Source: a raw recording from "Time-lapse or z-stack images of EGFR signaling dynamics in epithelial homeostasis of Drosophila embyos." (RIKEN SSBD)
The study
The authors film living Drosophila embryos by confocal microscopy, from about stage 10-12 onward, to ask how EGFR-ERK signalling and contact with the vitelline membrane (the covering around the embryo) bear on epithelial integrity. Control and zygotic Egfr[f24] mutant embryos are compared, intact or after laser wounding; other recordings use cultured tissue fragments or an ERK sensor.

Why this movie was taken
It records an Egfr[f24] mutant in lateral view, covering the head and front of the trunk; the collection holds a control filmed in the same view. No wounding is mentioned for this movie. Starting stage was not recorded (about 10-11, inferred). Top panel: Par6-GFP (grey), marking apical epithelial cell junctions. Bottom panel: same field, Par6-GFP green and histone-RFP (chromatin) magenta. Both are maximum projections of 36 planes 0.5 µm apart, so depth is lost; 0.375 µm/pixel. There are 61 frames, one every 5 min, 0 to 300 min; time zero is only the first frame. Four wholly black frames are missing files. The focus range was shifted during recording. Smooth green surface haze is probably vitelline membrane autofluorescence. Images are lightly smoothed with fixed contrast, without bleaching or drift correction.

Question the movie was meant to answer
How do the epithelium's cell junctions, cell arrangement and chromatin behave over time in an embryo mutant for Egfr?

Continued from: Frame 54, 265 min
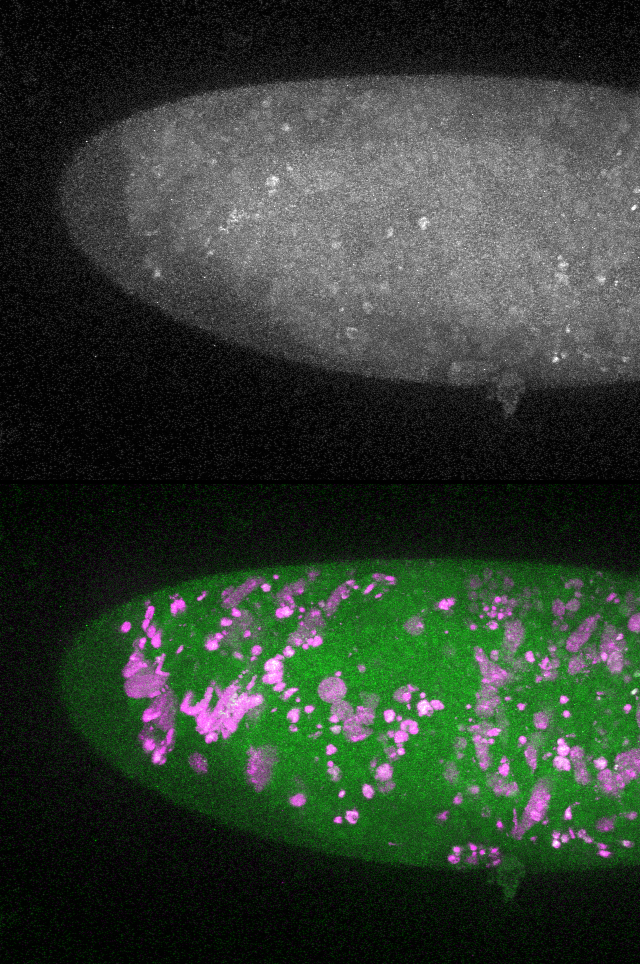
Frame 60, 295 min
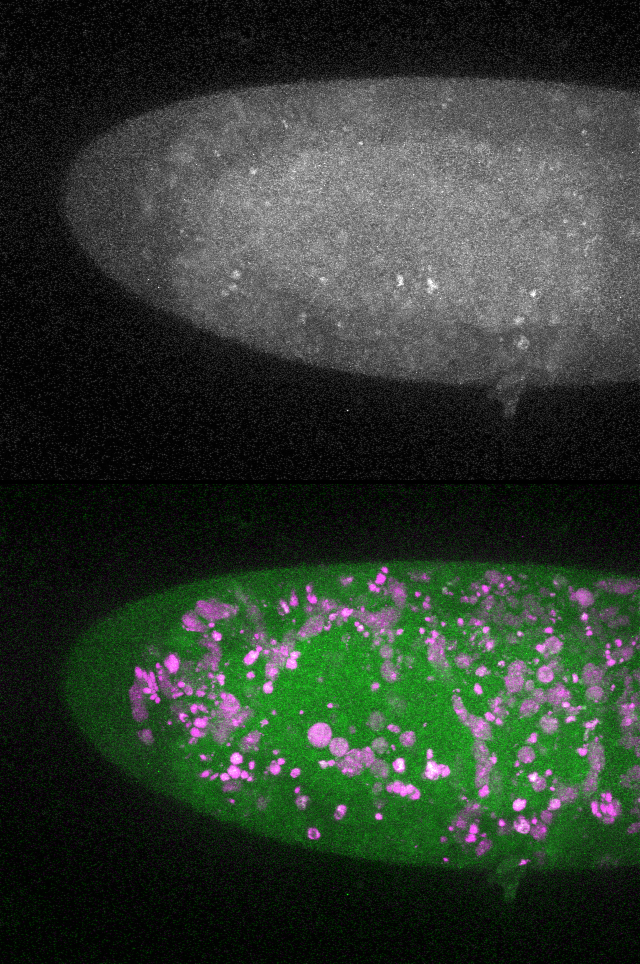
The yolk-filled contents are sloshing within the uncovered embryo, not simply advancing. The yolk front draws back toward the trunk by 270-275 min, and by 295 min chromatin clusters again lie far forward in the head. The comb-like chromatin is already back to compact clumps at 270 min, confirming motion during acquisition. Changing internal pressure or contraction of hidden tissue may drive this flow; body-wall muscle is unlikely if the inferred starting stage is right, because coordinated contractions normally begin later.

At mid-flank, the large chromatin sphere barely moves until 275 min, then slips ventrally and forward by nearly two of its own diameters. Its neighbours follow while roughly keeping their order, so local flow or rolling carries them together. A curved chromatin strand behind them persists, perhaps a row of nuclei in deeper tissue. Small groups of paler, evenly sized nuclei also show dorsally toward the rear, so some organised tissue survives inside the embryo.

Compact and ring-like chromatin bodies remain abundant, consistent with dying nuclei or laden macrophages and showing no net clearance. No Par6 mesh re-covers the flank.

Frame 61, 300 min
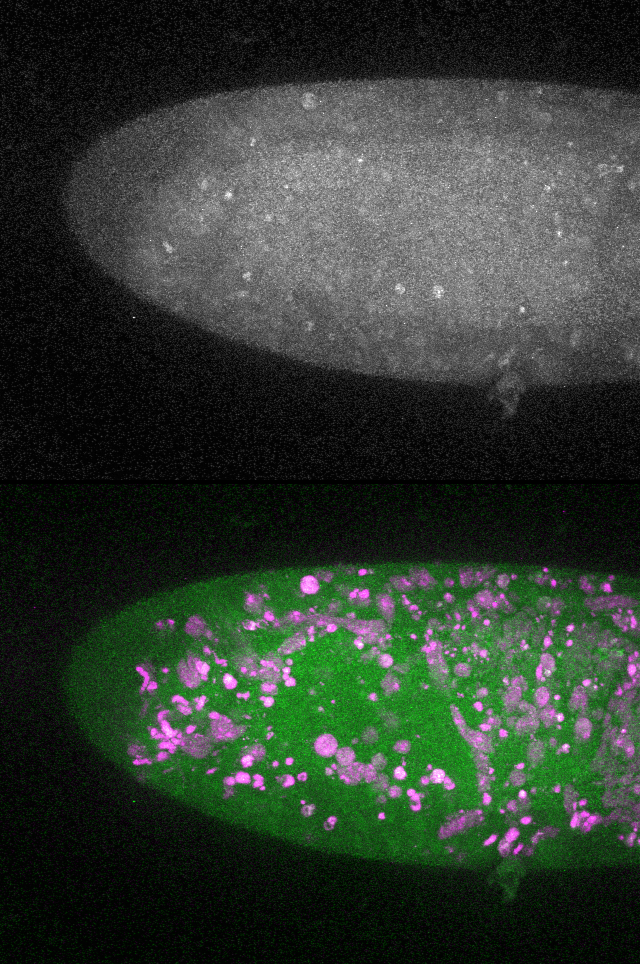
The uncovered embryo's contents keep flowing to the end, and organised tissue comes into view at the rear. A field of closely packed, evenly sized pale nuclei now lies at the rear edge of the view, where yolk haze is weaker; only its margin showed at 295 min. It has no Par6 outlines, so it is probably internal tissue carried into view, or epidermis seen below its junctions, rather than a restored covering.

Elsewhere the drift is mainly ventral but uneven. Long, pale chromatin bodies below the dorsal surface shift forward and ventrally by about 8 µm, while the mid-flank spheres slip about 4 µm ventrally and slightly rearward, still in order. Dorsal contents moving farther than those at mid-flank, and in a different direction, argue against rigid rolling and suggest slow circulation around the yolk. The curved strand moves with the spheres, as expected if deeper tissue is carried too.

Near the head tip, chromatin clumps become elongated and bent; motion during acquisition, deformation or active, corpse-laden macrophages could explain this. A large sphere newly visible dorsally was probably carried in from depth.

Chromatin debris remains abundant. This Egfr mutant thus ends without visible flank epithelium, although death, retraction and lost polarity cannot be fully separated, and one embryo cannot establish the cause.

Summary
The embryonic epidermis is a sheet joined at apical junctions, so it covers the embryo only while its cells survive, stay polarised and balance tension with the neighbouring amnioserosa. In this Egfr mutant the amnioserosa already seems lost at 0 min: where the control has large, intact nuclei, compact chromatin bodies lie without resolved junctions. The trunk and head still carry Par6 mesh, and dividing cells cause brief junction-poor patches. Compact bodies then multiply in the head from 40 min and in the trunk from 50-65 min; the head's packed nuclei and mesh are gone by 90-95 min and the front trunk lobe soon after. Clefts at segmental spacing fold the rest, whose cells are still joined at 105 min. Around 120 min its margin becomes a smooth, Par6-rich rim, which moves ventrally and leaves view by 165 min, while a dorsal patch, probably the germband's tail, withdraws rearward. Thereafter no junctional sheet covers the visible flank. Yolk and chromatin drift, gather near the head-trunk boundary by 225 min, surge forward at 265 min and still flow at 300 min.

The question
The movie answers partly. Junctions persist as a dense trunk mesh (0 min), disappear from the head (25-95 min) and weaken in the trunk without the cells separating (90-105 min). The remaining sheet moves ventrally as one piece (120-160 min; see 145 min) and none returns (165-300 min). Chromatin is compact from the start dorsally, then in the head (40-55 min), then in the trunk (55-65 min), so disintegration runs from amnioserosa and head into the front of the trunk. Death therefore probably precedes retraction. In the control filmed in the same view, head and amnioserosa stay intact; its trunk strip also sinks to the ventral edge, then rises and covers the flank. The mutant's lasting defect is thus the missing amnioserosa and head, and a flank that stays bare, rather than the ventral movement itself. Focus shifts, projection and the sheet leaving view prevent separating death, lost polarity and displacement. One mutant and one control cannot show that losing Egfr caused this.

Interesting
1. The trunk rim sinks ventrally at about 1 µm/min (120-160 min), against about 0.4 µm/min for the control's similar rim. Losing the amnioserosa may remove the tissue that holds the epidermis in place during germband retraction. The speeds are measured in one embryo each, the mechanism is a guess. Image myosin, cut the rim with a laser to measure recoil, and block amnioserosa death.

2. Rounded units about 10 µm across carry several compact chromatin pieces (from 185 min), and debris stays abundant. Macrophages may be saturated with corpses. Low to moderate confidence, since yolk flow also moves clumps: one lobed cluster travels about 60 µm (240-265 min), fastest as the yolk surges. Combine a macrophage marker with a caspase reporter, and remove macrophages.

3. The yolk front withdraws and then advances roughly 10-20 µm within 5 min (260-265 min), with uneven flow at 300 min. Losing the epithelium may release contents to pressure or contractions of hidden tissue. Flow is fairly certain, its driver unknown. Track yolk at faster intervals with deeper stacks, and inhibit myosin.

